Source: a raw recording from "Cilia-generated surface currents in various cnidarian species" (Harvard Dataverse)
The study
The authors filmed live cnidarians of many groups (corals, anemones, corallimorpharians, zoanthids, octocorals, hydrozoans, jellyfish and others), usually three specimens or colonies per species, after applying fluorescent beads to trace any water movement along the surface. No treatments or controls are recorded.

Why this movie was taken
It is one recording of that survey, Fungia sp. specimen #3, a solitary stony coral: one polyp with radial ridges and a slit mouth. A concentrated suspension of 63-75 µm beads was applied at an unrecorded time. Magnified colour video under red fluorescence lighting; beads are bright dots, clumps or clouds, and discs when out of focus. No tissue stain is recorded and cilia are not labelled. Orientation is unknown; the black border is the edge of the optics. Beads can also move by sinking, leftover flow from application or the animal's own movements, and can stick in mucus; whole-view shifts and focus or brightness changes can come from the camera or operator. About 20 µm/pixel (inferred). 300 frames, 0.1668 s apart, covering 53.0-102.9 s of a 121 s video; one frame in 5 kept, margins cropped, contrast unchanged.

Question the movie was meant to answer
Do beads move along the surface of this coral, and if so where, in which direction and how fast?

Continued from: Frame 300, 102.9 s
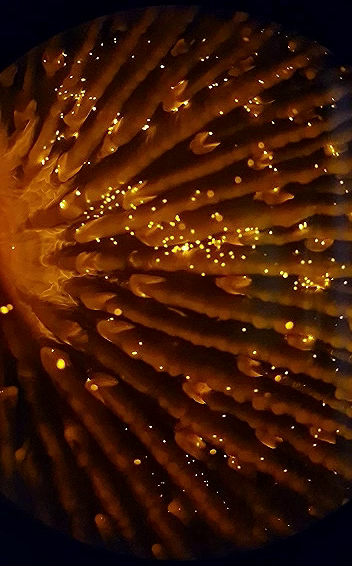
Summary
This Fungia polyp moves particles away from its mouth over a still surface, but through a field of small eddies rather than a smooth sheet. Sharp beads near the tissue move outward most strongly over the dark valleys (mean 0.08 mm/s); over crests and tentacles the mean is only 0.02 mm/s and about a quarter of the motion is mouthward. From 53 to 103 s at least 200 bead tracks close a loop, typically 0.1-0.5 mm across in 3.5-9.5 s, with a consistent sense at several sites. Ciliary driving is the likeliest motor; ciliary vortices are known close to the tissue of other corals [PMC7200650].

Clumps near tentacles persisted because beads circulated there, with some stuck to tissue or mucus. An inner group rotated, drew into a knot at 75.7 s and kept exchanging beads; a ring of beads formed around a contracted tentacle at 88.7 s. Above the surface, defocused beads drifted slowly across the septa, and a stream left the oral tissue at 0.06-0.09 mm/s, fading to 0.04-0.05 by 102.9 s. The surface flow hardly weakened, and visible sharp beads fell by about a third, consistent with export. No tentacle grasping or inflation was seen, so the movie supports clearing and stirring rather than feeding.

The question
Yes. Beads move along this coral, chiefly from mouth to rim: nearly four-fifths of moving sharp beads have an outward component. Moving sharp beads typically travel at about 0.09 mm/s, one in twenty above 0.2, and the fastest near-rim streams at about 0.3. Mean outward speed stays near 0.05 mm/s throughout. Mouthward motion is real but local, beside tentacles and over crests (53-55 s, 65 s, 88 s). Defocused beads travel at 0.01-0.09 mm/s; one beside the mouth ran toward it at 0.1 mm/s (53-58.5 s). Direction is clear but the motor is not: bead heights, application time and cilia are unknown, and looping paths are seen only in projection. Speeds depend on the inferred scale.

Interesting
1. Two layers move differently. Discs over the mid-disc travel 0.8-1.9 mm in 50 s, increasingly across the septa, and many change heading together, while sharp beads nearby stream along valleys. In specimen 2 large discs also sweep in a broad arc across the septa. A slow drift of the overlying water probably overlies the ciliary flow. Fairly sure; depth-resolved tracking beside a bead-only dish or a coral with arrested cilia would test it.

2. The septal relief seems to pair outward valley flow with return flow over crests and tentacles. In one pocket the valley runs outward at about 0.07 mm/s and the crest mouthward at 0.05. Such eddies could delay particles long enough for sampling, or mainly renew water at the tissue. The opposed flow is well supported, its function is a guess; side-view imaging with oxygen mapping, with and without beating cilia, would separate these.

3. Water above the oral tissue goes outward without visible feeding. Coral cilia can carry particles toward or away from the mouth [PMC7200650], so food might change this pattern; that is a guess. Food extract and food-coated beads, compared with plain beads, would test it.

